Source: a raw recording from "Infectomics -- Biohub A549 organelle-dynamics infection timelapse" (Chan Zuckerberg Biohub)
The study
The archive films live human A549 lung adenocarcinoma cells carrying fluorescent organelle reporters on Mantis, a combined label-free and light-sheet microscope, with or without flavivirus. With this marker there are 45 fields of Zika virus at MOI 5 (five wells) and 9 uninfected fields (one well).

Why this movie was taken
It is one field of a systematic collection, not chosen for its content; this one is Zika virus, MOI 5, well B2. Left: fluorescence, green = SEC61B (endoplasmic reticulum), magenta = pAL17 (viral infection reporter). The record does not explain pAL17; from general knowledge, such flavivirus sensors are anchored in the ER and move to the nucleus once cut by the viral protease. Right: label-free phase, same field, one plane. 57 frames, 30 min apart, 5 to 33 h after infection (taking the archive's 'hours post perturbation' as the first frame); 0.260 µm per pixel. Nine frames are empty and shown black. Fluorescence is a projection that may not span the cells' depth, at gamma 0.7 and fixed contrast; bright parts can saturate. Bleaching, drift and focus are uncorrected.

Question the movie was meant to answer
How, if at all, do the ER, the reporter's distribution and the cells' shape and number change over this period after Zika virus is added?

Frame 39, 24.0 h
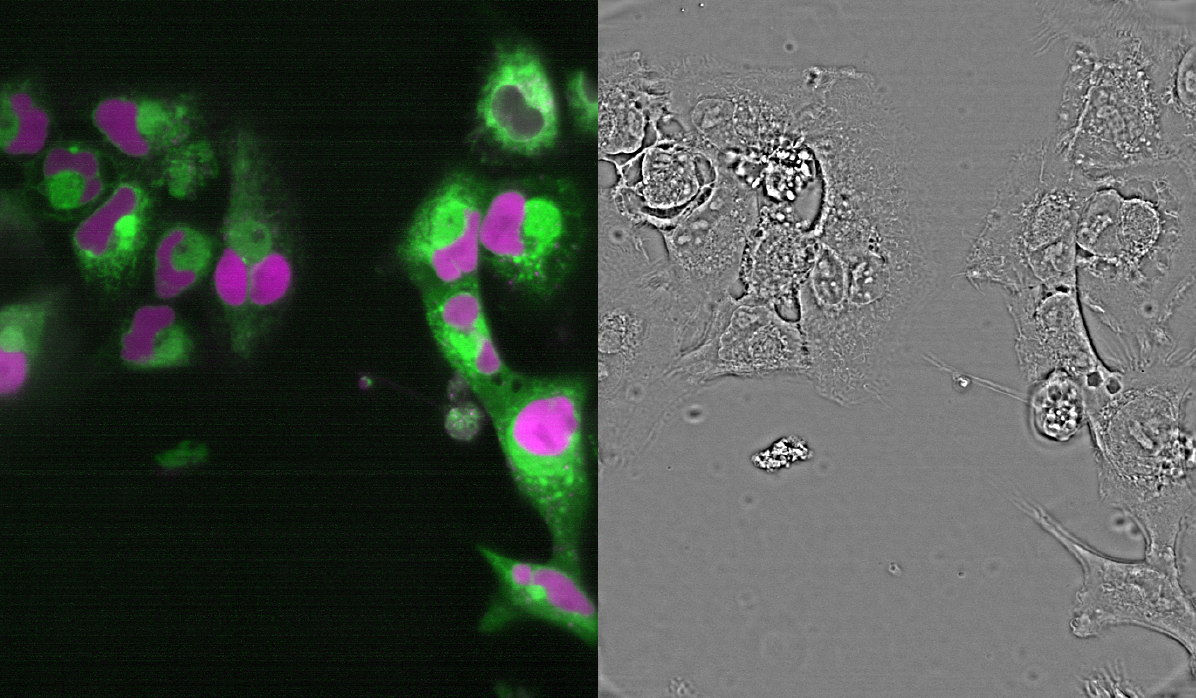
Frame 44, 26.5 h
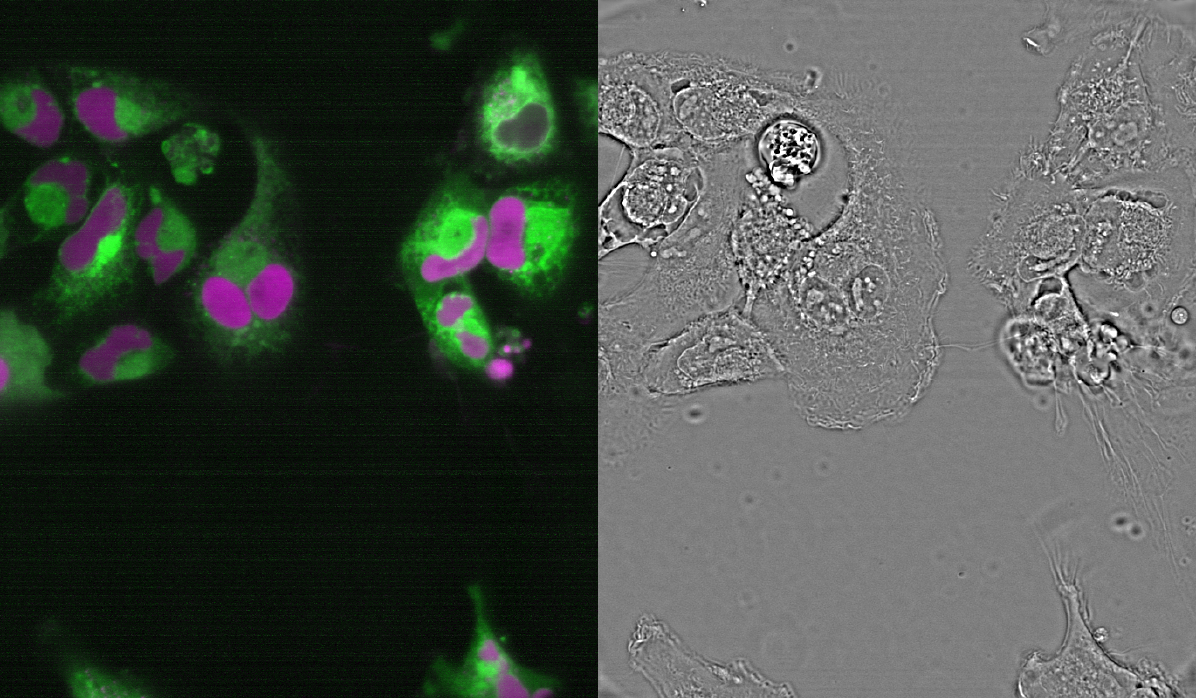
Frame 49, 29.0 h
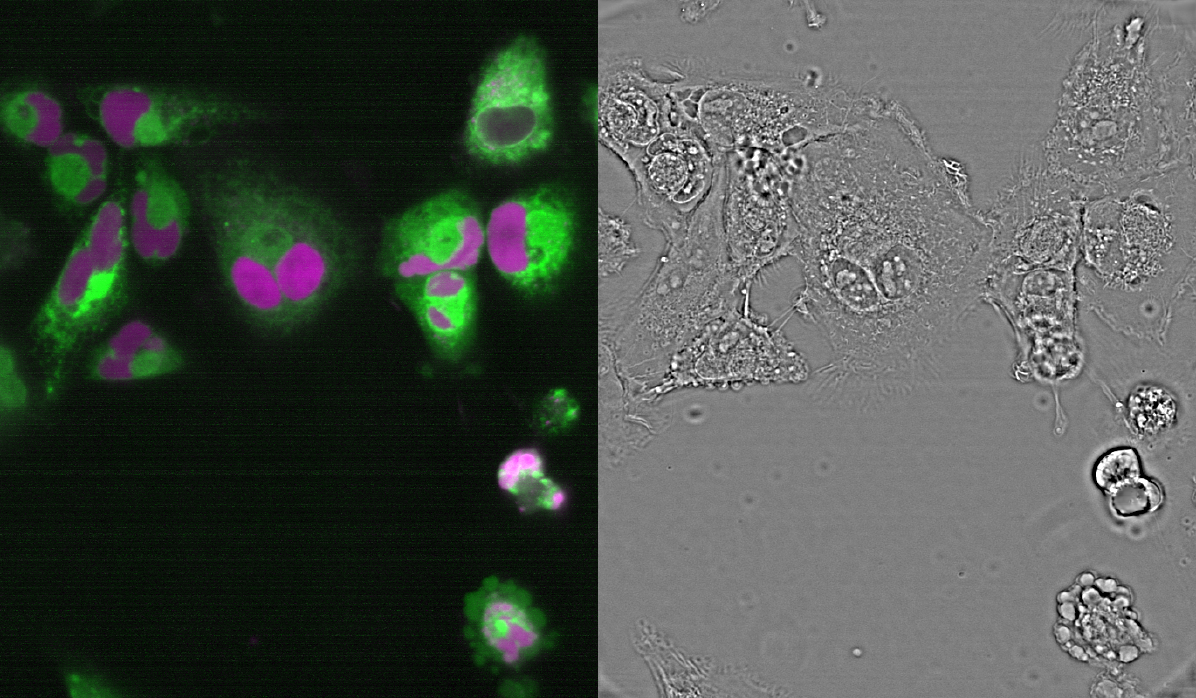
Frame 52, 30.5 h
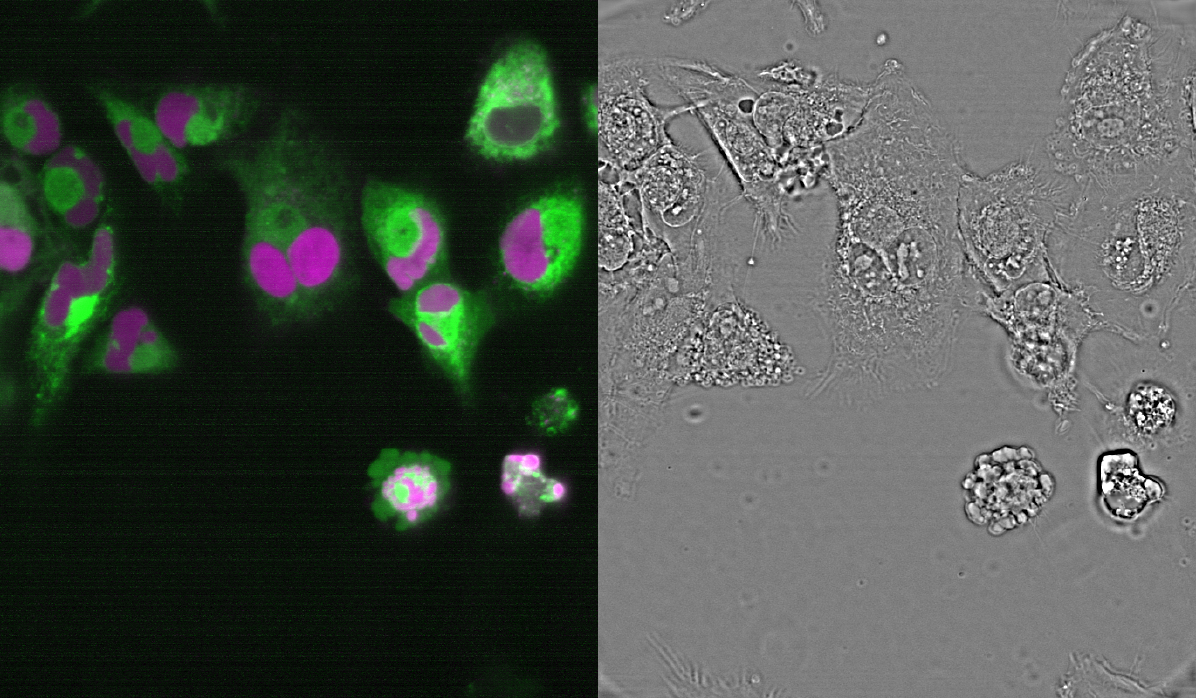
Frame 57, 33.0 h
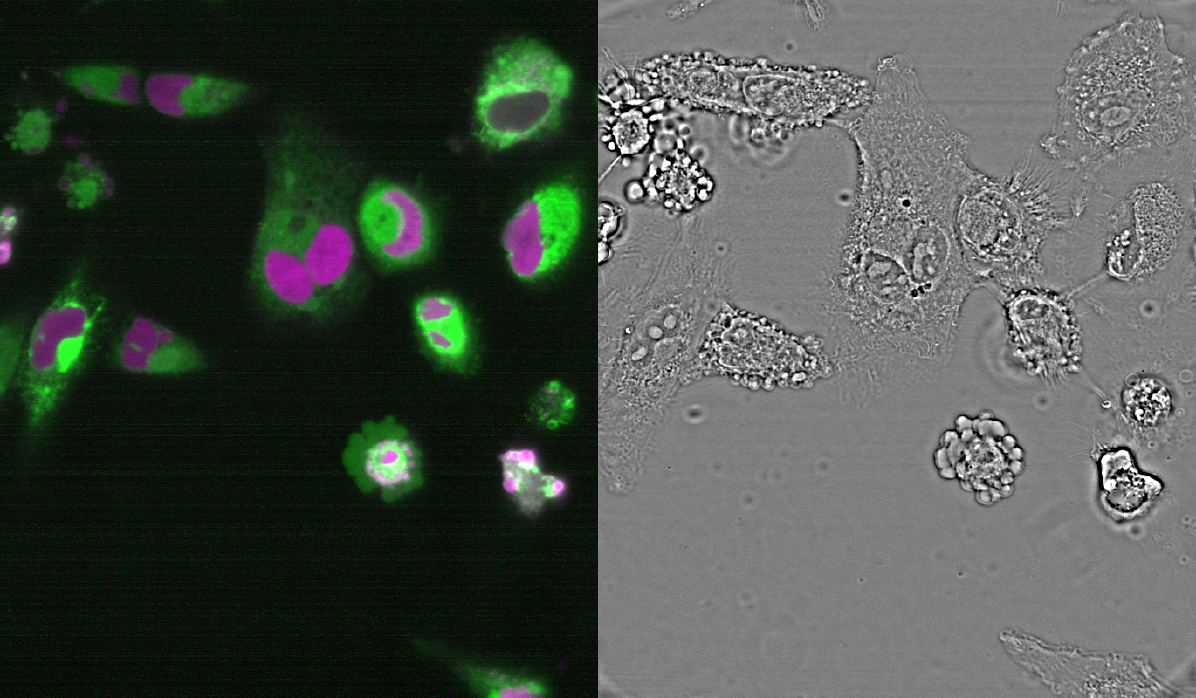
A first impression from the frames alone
Reversible collapse: a cell with a fragmented nuclear signal moves as a blebbing sphere, respreads into a spindle, then blebs again. Seen: the cell rounds with large blebs at 28.0 h, moves across the open space, is spread and polarised at 31.5-32 h, and is a blebbing sphere again at 33 h. Its pAL17 changes from a lobed nucleus to a cluster of small bodies around the ER mass, and this cluster persists while the cell is spread. Established: committed apoptotic cells do not normally respread, while confined or weakly adherent cells can switch to bleb-driven motion. Inference: infection may leave the cortex hypercontractile, so the cell oscillates between adhesion and contraction. It may instead be recovering from partial caspase activation (anastasis), or be arrested in a failed mitosis with micronuclei. It shows that phase morphology alone can overcount death.

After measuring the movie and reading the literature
Infected cell blebs, respreads, then blebs again
One lung cell carrying an active Zika reporter looked as if it were dying, moved for hours as a ball of blebs while its nuclear signal broke into many bodies, then spread out for about an hour before blebbing again; one other cell, in another well, showed a similar shape cycle.

Caspase, DNA, lamin, membrane-integrity and myosin tests are missing and cannot be made from these data, so cause and mechanism stay untested. The observation itself is real.

A reporter-positive cell, born from a division at about 17 h, migrated as a spindle with its nucleus notched around a bright ER ball. From 28.0 to 31.0 h, seven consecutive frames, it is a ball of large blebs. Yet it moves 51 µm net between 29.0 and 31.0 h, at times with an anchored tail. Dead remnants nearby stay still and static specks shift by at most one pixel. At 31.5 h it is a smooth spindle with a ruffled tip, its aspect ratio rising from 1.1 to 2.9; at 33.0 h it is a blebbing ball again. Phase and fluorescence agree, so projection did not make the cycle.

Between 30.0 and 30.5 h the lobed nuclear signal becomes a cluster of rounded bodies, kept while the cell is spread. The counts show this only weakly: maxima overlap (6-11, then 9-16), and most frames give one connected component. Projection may hide links between bodies. Bright area and total reporter are broadly kept, though one frame is an outlier, nuclear brightness rises slightly at 30.5-31.0 h and cell area falls about 14%; some compaction is possible. In the mother's mitosis the reporter became nearly even (p95/p10 2.7-3.5); here it is 45-103 at eight frames measured. A breakdown shorter than 30 min could be missed.

Across five Zika movies I found the full cycle in two cells: this one and one in A3, blebbed at 30.5 h, spread at 31.0-31.5 h, blebbed at 32.0-32.5 h and flattening at 33.0 h. A3 is saturated and partly out of field at first. A third, also in A3, is suggestive. None was seen in A4, B3, B4 or one control, but these were not searched exhaustively. Against specificity, a reporter-negative cell in this same field blebs heavily after division and respreads.

I favour reversible contraction of an interphase cell alive at the time, about 60%. Slow or interrupted apoptosis is the main rival, about 27%, and the final return to blebbing suits it.

The record reports none of this. The nearest paper I opened, PMC5850402, follows Zika reporter A549 cells to death scored by DIC morphology; what remains new is two examples of reversal, one with a many-bodied nucleus. Blebbing and contraction in infection, and nuclear fragmentation by contractility, are known. For these two cells, a blebbing shape at one time did not mark final collapse; how often this happens is unknown.

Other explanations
1. Slow, incomplete or interrupted apoptosis, including anastasis: about 27%. For: infected cells in this field die by blebbing; A549 cells with Zika activate caspase-3 (PMC5850402); the slight compaction and renewed blebbing at the end. Against: reporter retained, respreading and movement. Caspase was not imaged, so not excluded.
2. Failed mitosis with micronuclei: about 6%. Against: reporter concentrated in every frame, lobing preceded blebbing, last division about 17 h. A breakdown shorter than 30 min is not excluded.
3. Ordinary post-mitotic blebbing: about 2% for this cell. It exists here: 1 reporter-negative cell divides at 16.5-17 h, blebs heavily and gradually respreads. Blebbing then respreading is therefore not specific to infection.
4. Identity swap or stage artefact: about 2%; every frame tracked, drift at most 1 px.
5. Reporter in non-nuclear vesicles: about 3%; against it, the single nucleus disappears as bodies appear and bright area is kept.

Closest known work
Nearest opened: PMC5850402 (passages read): Zika protease reporter in live A549 cells, nuclear translocation then death. Same: cell line, virus, sensor type, time-lapse. Differs: death was scored from DIC morphology; the passages I read mention no blebbing or reversal. Left as new: one clear and one supporting example of reversal in this setting, with a many-bodied nucleus in one.
PMC9640912 (passages read): ER plus nuclear-translocating protease reporter in live dengue infection. Differs: passages returned concern translocation and ER signal, not cell shape.
PMC5425256 (abstract, not opened): vaccinia F11 drives RhoC-ROCK contraction; says contraction and blebbing are frequent in viral cytopathic effect. Different virus; no nuclear fragmentation mentioned in what I saw.
PMC6249643 (abstract opening, not opened): label-free live imaging of cytopathic effects with other viruses.
PMC3206950 (abstract opening, not opened): interphase micronuclei from coupling of blebbing to nuclear budding. No Zika in what I saw; there micronuclei are entrapped in blebs, here blebs hold almost no reporter.
PMC5527285 (abstract, not opened): raised actomyosin contractility fragments nuclei, and inhibiting it restores them; reports envelope rupture, for which I see no sign.
PMC13288479 and PMC8699624 (abstract openings, not opened): asymmetric perinuclear or toroidal Zika compartments, the former including A549; possible source of the ER ball.
PMC6170572 and PMC5655817 (abstract openings, not opened): anastasis.

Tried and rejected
A phase-contrast census rose with time in all 5 Zika movies but mixes blebbing with density and debris (the control starts at 8.4%), so it is not used as evidence. The first drift test failed with a software error; static specks replaced it. Peak counting did not separate the nuclear states cleanly. In A3 the reporter saturates (49-1747 pixels) and p95/p10 is only 10.7-20.2, so that cell cannot support the no-mitosis argument as strongly; only its shape is used. Segmentation at main frame 23 merged neighbours (3746 µm²) and was ignored; at frames 26-28 it may include the sister. A B4 cell contracts with blebs at 32-33 h but the movie ends before any reversal, so it was not counted.
Projection and sampling: the projection could hide thin links between nuclear bodies, overlay bodies at different depths, or miss depth when the cell rounds, which may explain the swings in total reporter at frames 49 and 52. It cannot produce the shape cycle, since the single-plane phase image and the fluorescence agree. Sampling every 30 min can miss short events.

